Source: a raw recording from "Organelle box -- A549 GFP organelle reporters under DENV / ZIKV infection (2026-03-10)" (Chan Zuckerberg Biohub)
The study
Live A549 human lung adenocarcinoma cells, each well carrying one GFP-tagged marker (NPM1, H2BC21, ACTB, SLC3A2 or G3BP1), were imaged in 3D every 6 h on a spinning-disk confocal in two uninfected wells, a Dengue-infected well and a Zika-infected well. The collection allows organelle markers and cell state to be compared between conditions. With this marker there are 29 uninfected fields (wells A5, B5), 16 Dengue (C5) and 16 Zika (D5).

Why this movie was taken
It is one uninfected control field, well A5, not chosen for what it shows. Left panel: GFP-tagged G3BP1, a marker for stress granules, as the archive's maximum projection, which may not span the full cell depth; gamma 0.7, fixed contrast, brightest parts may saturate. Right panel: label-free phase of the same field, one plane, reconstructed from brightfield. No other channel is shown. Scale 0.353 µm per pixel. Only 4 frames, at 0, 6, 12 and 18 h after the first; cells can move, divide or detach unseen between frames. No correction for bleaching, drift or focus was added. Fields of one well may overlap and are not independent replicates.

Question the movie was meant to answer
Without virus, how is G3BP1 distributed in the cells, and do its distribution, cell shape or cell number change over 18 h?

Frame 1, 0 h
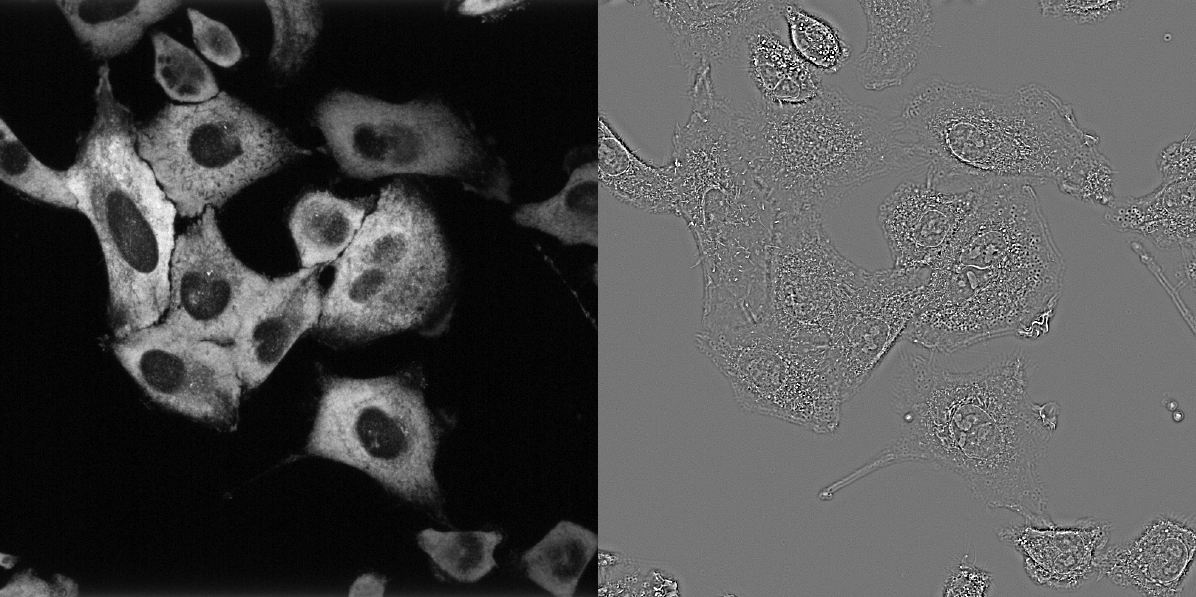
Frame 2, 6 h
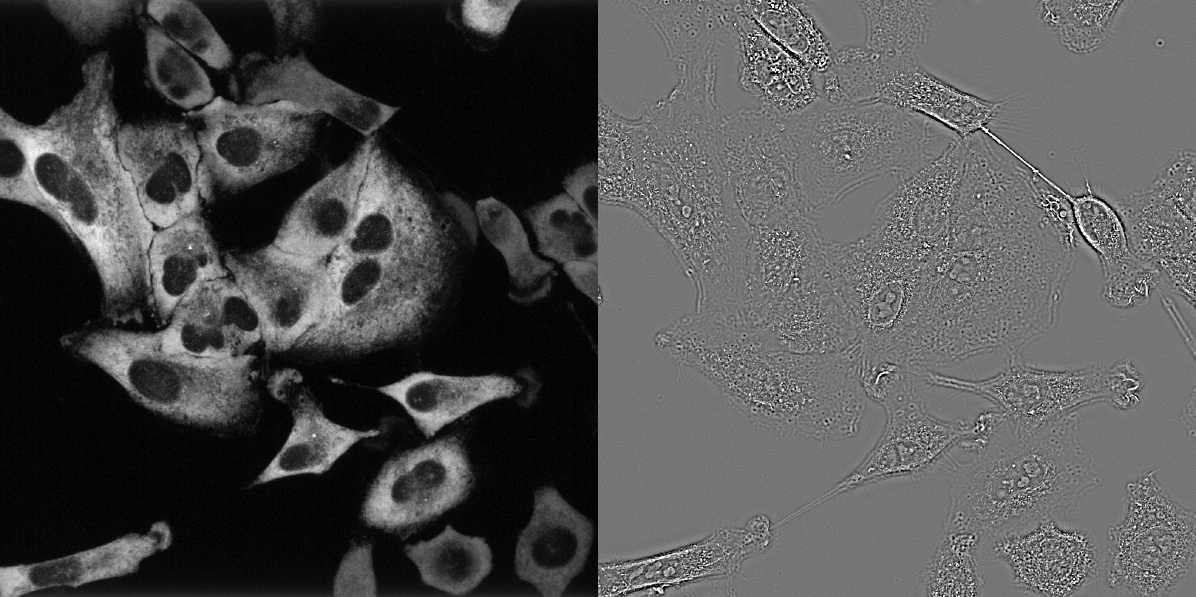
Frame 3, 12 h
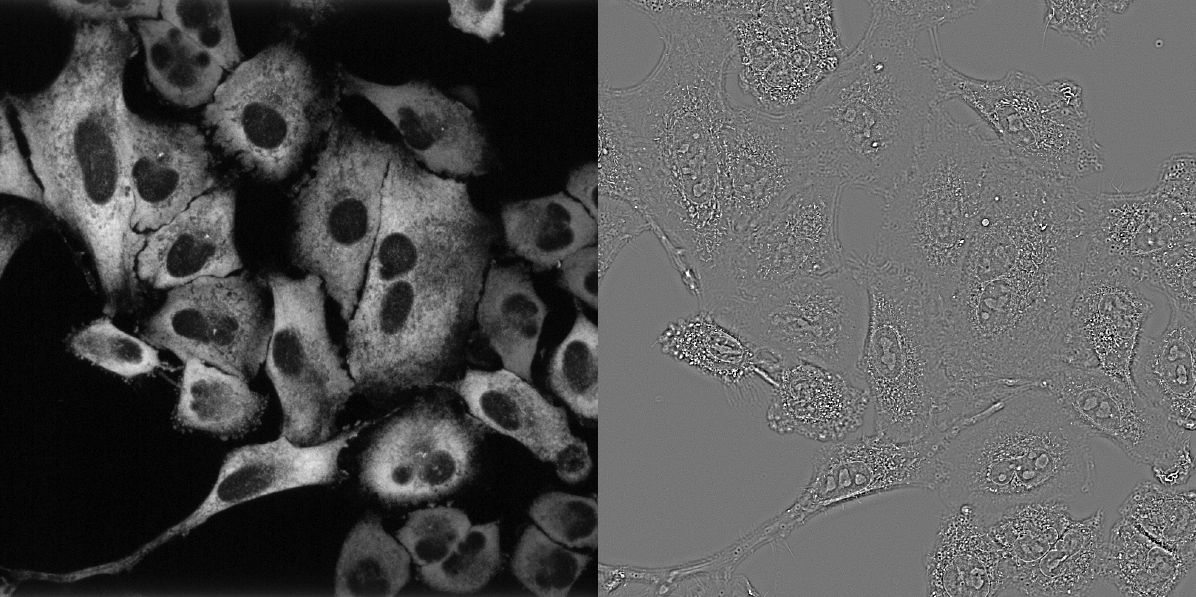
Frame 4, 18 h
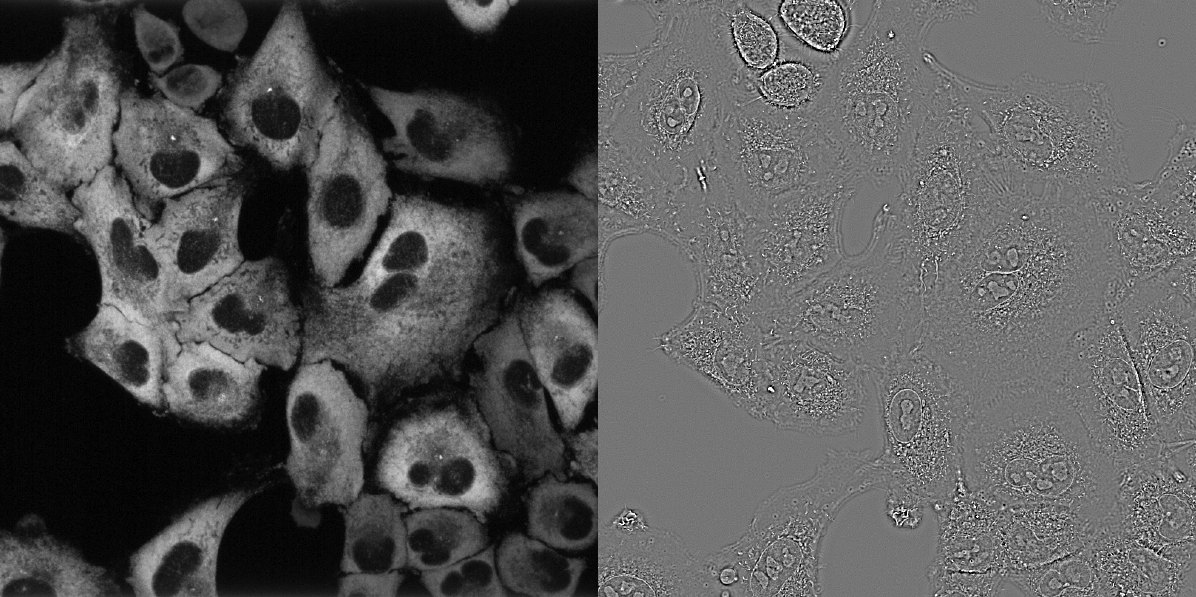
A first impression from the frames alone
One compact G3BP1 focus sits on the hollow side of the nucleus, frame after frame. Seen: several cells carry one bright G3BP1 spot or short streak of about 1 µm. It usually lies in a slightly dimmer patch of cytoplasm facing the nuclear indentation, or between two nuclear profiles. Known: stress granules normally form as many scattered bodies, while the centrosome and Golgi often occupy the nuclear hollow. Inference: this may be a basal G3BP1 pool at the centrosome, Golgi or a lysosome cluster, or an aggresome of the tagged protein. The first would be an unexplained G3BP1 location in uninfected cells; the second a reporter artefact that could bias automated granule counts in the virus wells.

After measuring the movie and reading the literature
Bright G3BP1 spot in dim cytoplasm, without virus
In uninfected lung cancer cells, at least 65 of 277 segmented nuclei had a bright spot of about 1 µm of the stress-granule protein G3BP1 within 10 µm, usually in a dimmer patch of cytoplasm, but what the spot is, and whether it prefers the hollow side of the nucleus, could not be settled.

The tests that would identify this structure could not be run: there is no centrosome, Golgi or lysosome marker, no endogenous G3BP1 stain and no other GFP line. Two tests that could be run came out against parts of the claim. When all foci are counted, they are not significantly closer to segmented nuclei than random cytoplasm is (44 of 123 beyond 10 µm, p=0.61), although missed nuclei and edge detections blur that test. The hollow-side preference is not significant in the main movie (p=0.20; p=0.08); it is clear in one of four uninfected fields, which drives the pooled p=0.0002.

What is seen is narrower. G3BP1 is mostly diffuse in the cytoplasm, but compact bright foci of about 1.1 µm are present in all four main frames and in three more uninfected fields from both wells. Dark spots of the same strength are almost absent (1 in 16 frames), so noise does not explain them. Within about 10 µm, 65 of 277 nucleus-observations have a focus, 63 of them one only. Detector recall is 40%, so this is a lower bound and 'single' is provisional. The same cells recur across frames.

The firmest result is the dim surround: 74 of 75 foci lie in cytoplasm dimmer than matched points, at 0.62 of its level, compared with 145 of 233 and 0.95 for injected spots. It holds in each field, in the last frame alone (33/33) and away from the nucleus (35/36). A membrane-rich centre such as the Golgi would look like this; that is inference. Maximum projection of a thin region or a hidden nuclear lobe could also contribute. Projection can likewise merge two bodies into one or miss bodies outside its depth.

None of seven rounded mitotic-looking cells has a focus, but with 65/277 in interphase this is expected 15% of the time, so loss at mitosis is not shown. Focus amplitude rises with cell GFP level, which weakly disfavours autofluorescence.

Zika and Dengue fields provide a positive control, with cells carrying many scattered granules. The uninfected focus differs in number, so automated counts could score it wrongly as a stress response.

I favour a small GFP-G3BP1 accumulation in a cytosol-poor region; aggregate, RNP granule and lysosomal pool remain open. The record is silent. The nearest paper opened is PMC8586448, on lysosomal G3BP1 without stress granules. Ten searches found no report of this focus.

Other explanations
The rivals overlap with one another and with the location above.
1. Aggregate of tagged G3BP1, about 30%. For: a compact single body in a tagged line. Against: about 1 µm, far below the >15 µm² used for aggresomes in PMC6733845. Not excluded; needs endogenous antibody.
2. Basal RNP granule or P-body, about 25%. Against a canonical stress response: foci are far fewer than the scattered granules of Zika/Dengue cells. P-body marker needed.
3. Lysosomal G3BP1 pool, about 15%. Known in principle; many puncta would be expected more readily (inference).
4. Autofluorescent lysosome or lipofuscin, about 12%. Against: amplitude rises with cell GFP level (Spearman 0.58, slope 1.06, n=80), and unselected 90th-percentile maxima are 60, 104, 113 across GFP terciles. Weak test: contrast selection drives the slope toward 1 and texture also scales; relative maxima do not rise (0.57, 0.58, 0.49). Needs another GFP line.
5. Noise or detector artefact, under 3% for the foci as a class, though individual edge detections are included. Projection may create the dim surround by stacking a nucleus or thin region over the focus: less likely beyond 2.5 µm (35/36 still dim) but not excluded, since nuclei were segmented from the same projection.

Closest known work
Nearest opened: PMC8586448, a review stating that without stress granules G3BP1/2 reside on lysosomes and tether the TSC complex. Same: a G3BP1 pool in unstressed cells. Left as new: a compact focus of about 1 µm in a dim patch of live uninfected A549 cells, if it is not a tag artefact.
PMC8595238 (opened): RNA-binding proteins and translation factors at centrosomes. Differs: no G3BP1 in the passages returned.
PMC9033585 (opened): aggresomes at centrosomes after proteasome inhibition. Differs: inhibitor needed, passages do not mention G3BP1.
PMC6733845 (opened): G3BP1 inhibits p62/USP10 aggregation. Differs: passages do not show a basal G3BP1 focus.
PMC6627235 (opened): satellite proteome; no match for G3BP.
PMC11185092 (opened): G3BP1-GFP knock-in colon cells; my words returned no passage, so its baseline was not determined.
PMC12216156 (not opened; abstract): G3BP1/2 condensates in beta cells at fasting glucose. Same: condensates outside classical stress. Differs: glucose-regulated, cell type.
PMC5573351 (not opened; abstract): DDX3 at centrosomes. Differs: another protein.

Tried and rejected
Two earlier detectors fired on edges and texture. The angle test had few usable nuclei and reversed in B5_5 (n=2, both behind), pooled others p=0.013 at z>4.5, 0.07 at z>5, 0.53 at z>6. Enclosure in infected fields: DENV_2 p=0.003 (n=15), 0.19 stricter; ZIKV_3 p=0.65. Dim-patch ratios in a check and the unmatched bias comparison in checks are replaced by a check, which uses the same measure and threshold for real and injected spots. My earlier 'lost at mitosis' and 'close to the nucleus' arguments are withdrawn. Phase shows no distinct structure: -16.9 (sd 20.0) at foci v -11.0 (19.5) around, one plane. Foci per nucleus over time 0.27, 0.35, 0.23, 0.43: no clean trend, focus uncontrolled.

